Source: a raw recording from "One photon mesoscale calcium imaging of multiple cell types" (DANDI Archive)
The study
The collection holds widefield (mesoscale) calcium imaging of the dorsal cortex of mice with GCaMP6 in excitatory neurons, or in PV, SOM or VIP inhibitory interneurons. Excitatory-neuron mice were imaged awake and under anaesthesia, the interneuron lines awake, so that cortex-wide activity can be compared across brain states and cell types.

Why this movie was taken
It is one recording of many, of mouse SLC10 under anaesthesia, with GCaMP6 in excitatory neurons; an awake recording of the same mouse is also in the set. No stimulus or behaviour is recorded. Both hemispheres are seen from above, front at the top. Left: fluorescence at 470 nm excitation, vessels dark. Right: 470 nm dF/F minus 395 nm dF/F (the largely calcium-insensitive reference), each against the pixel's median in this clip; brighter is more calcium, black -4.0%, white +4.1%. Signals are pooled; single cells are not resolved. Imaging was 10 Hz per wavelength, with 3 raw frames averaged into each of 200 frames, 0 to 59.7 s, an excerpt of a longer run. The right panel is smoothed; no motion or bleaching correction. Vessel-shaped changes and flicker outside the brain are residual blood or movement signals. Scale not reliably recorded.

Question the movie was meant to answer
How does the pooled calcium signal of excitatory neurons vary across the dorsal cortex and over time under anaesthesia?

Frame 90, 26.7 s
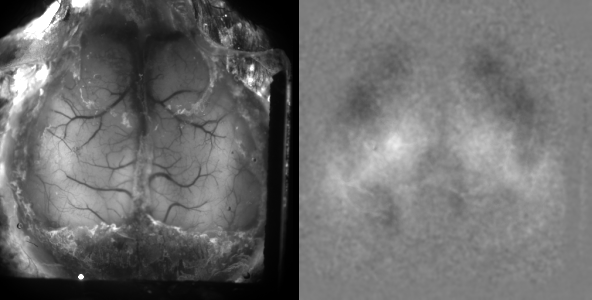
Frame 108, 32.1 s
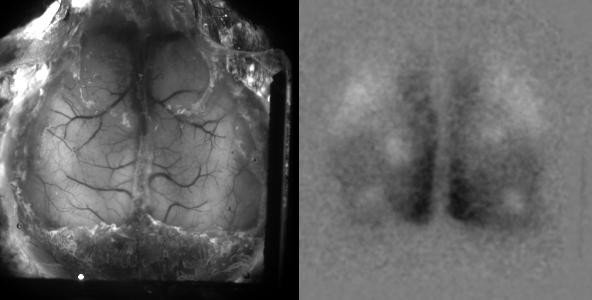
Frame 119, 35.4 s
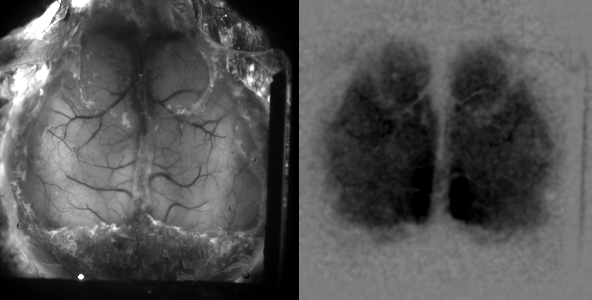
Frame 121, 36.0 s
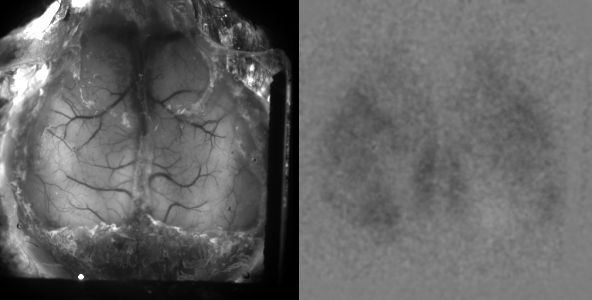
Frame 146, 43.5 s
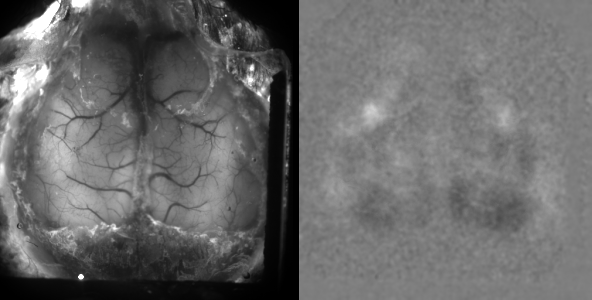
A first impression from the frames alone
The network seems to replay the same short sequence after two global lows 15 s apart. Seen: after the low ending at 26.7 s, the oblique band is active, and 0.3 s later four lows appear (a medial somatosensory and a visual pair) with compact anterolateral foci. After the 41.4 s low, the band leads at 42.0-42.3 s, the same four-patch low layout appears at 42.6 s, and anterolateral foci peak at 43.2 s and persist at 43.5 s. The notes count band-led exits but miss that the next step also matches. Established: up states can start at preferred sites and spread along connections. Inference: release from silence may put circuits into a near-common starting condition, so that connectivity dictates a repeatable trajectory, as a reset would. With only two clear examples, chance resemblance among recurring patterns is possible. The 25.2 s exit aborted into a posterior relapse, although faint anterolateral foci still appeared.

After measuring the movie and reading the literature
Recoveries from cortical silence: similar, but no replay
In one anaesthetised mouse, only 2 of 7 recoveries from cortex-wide quiet showed the claimed sequence of activity, and that match is no better than picking the best pair from random moments, although the seven recoveries as a group were somewhat more alike than chance during the first second.

The claimed replay does not pass its main test. The full band, four-patch, foci sequence appears in 2 of 7 recoveries from cortex-wide lows in this 60 s clip, and once one allows for having chosen the best of 21 pairs, random moments match as well in 21-55% of draws with aligned sequences and 87% with free warping. Taken alone, the pair looks unusual (p 0.01-0.04), which is why it caught the eye.

What is seen: the two lows (r=0.90), four-patch maps (0.76) and foci maps (0.69) do match. The first step does not: the bands correlate only 0.37-0.43, because medial posterior cortex has recovered at 90 but is still strongly suppressed at 141-142. The foci also arrive with different timing. The other exits begin from medial posterior cortex (24), diffusely (56, 121) or from paired medial spots (74); exit 85 has a band and relapses. Thirteen bands away from exits are not, on average, followed by the patches.

A weaker form survives. The seven exits as a group are more alike than random onsets over the first second (p=0.000-0.012; p=0.056 with free warping). At 0.6 s all 21 pairs correlate positively, mean 0.47, with anterior above posterior signal in 7 of 7. Recoveries from regional posterior lows show no such similarity. Several results count against it: corrected p at the best lag ranges from 0.005 to 0.11 with the threshold, the best lag moves, circular shifts give p=0.03, one spatial component carries most of the 0.6 s effect, two of the seven maps are relapses, and the 0.6 s peak repeats in 0 of 3 other movies. Similarity is at chance at recovery itself, which argues against a common starting state and against simple carry-over of the indicator signal.

Untested: why. Reset, connectivity and thalamic drive are all inference. Averaging to 0.3 s can hide or alias fast waves, so onset sites are uncertain; the excerpt limits the count to seven exits in one mouse. Baseline subtraction could not make these maps, and no movement was measured.

The nearest opened paper, PMC13333928, already reports organised propagation out of suppression in mice; PMC5401891 a conserved repertoire of waves; PMC7835516 variable, bilaterally mirrored bursts in rats. What is left is a weak, post hoc similarity after global lows, worth testing in the full run. No source paper was located.

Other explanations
(1) No post-low effect; chance resemblance in a low-dimensional set of patterns, five components holding about 83% of spatial variance (about 38%). For: selection-corrected p 0.21-0.87; seven events, one clip; 0.6 s peak in 0 of 3 other movies. Against: group means above random and regional recoveries.
(2) Reset to one fixed trajectory, as first inferred (about 5%). For: 2 of 7 exits, single-pair p 0.01-0.04. Against: different leading sites, chance similarity at recovery, different timing.
(3) Fixed band-to-patch transition independent of lows (about 1%). Against: 13 non-exit band runs, mean patch match 0.03, 0.00, -0.03 at 0.3, 0.6, 0.9 s, near the overall 0.07; a few (102, 107, 132, 148) reach 0.5-0.7 at some lag.
(4) Processing (about 1%). Subtracting a per-pixel median cannot create time-varying maps. Averaging 0.3 s can merge or alias fast waves, so order within a step and the apparent onset site may be wrong; the 60 s excerpt limits events to seven. GCaMP decay carrying over the low would make lag 0 most similar, which it is not. Movement or blood: no shift, bilateral, not vessel-shaped, brain-confined.

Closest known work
Nearest: PMC13333928 (opened in passages): mouse burst suppression; bursts consistently start in lateral sensory or visual areas and propagate medially to motor regions. Same: organised exit from suppression. Differs: single-cell calcium with ECoG under isoflurane; here leading sites vary and 2 of 7 share a sequence. Left as new: only the weak map similarity 0.6 s after recovery, in seven exits.
PMC5401891 (opened in passages): mouse voltage imaging; global waves form a conserved repertoire of motifs under barbiturate. Same: recurring cortex-wide patterns. Differs: no test of similarity after global lows.
PMC7835516 (opened in passages): rat isoflurane; bursts start at shifting foci, vary in propagation, mirror between hemispheres. Same: bilateral focal exits. Differs: rat, faster imaging; argues against a fixed reset.
PMC11116703 (opened in passages): wide-field ICA, retrosplenial prominence in deep isoflurane; no exit test.
PMC5328594 (not opened): cortical motifs, anaesthetised and awake mice.

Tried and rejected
Tests needed and run: similarity at lags -4 to 9; seven exit definitions and circular shifts; non-exit bands and component removal; best-pair correction with free, rigid and claimed alignments, with random onsets anywhere and with onsets more than 5 frames from any exit; regional posterior lows aligned to their low and to their recovery. Regional lows aligned at the low are alike at lag 0 (0.52), as expected from choosing them by pattern. Not possible: full run, 10 Hz frames, decay of similarity with many events, electrophysiology. My first draft dismissed the group effect as GCaMP carry-over and called the finding not real; a check went against that and I changed it. It also said lows are rare in the other movies; a check shows deep lows in awake SLC10, so that statement is withdrawn. Motion, splicing and vessel artefacts rejected. Frames after about 165 excluded for a shift in baseline and edge signals.

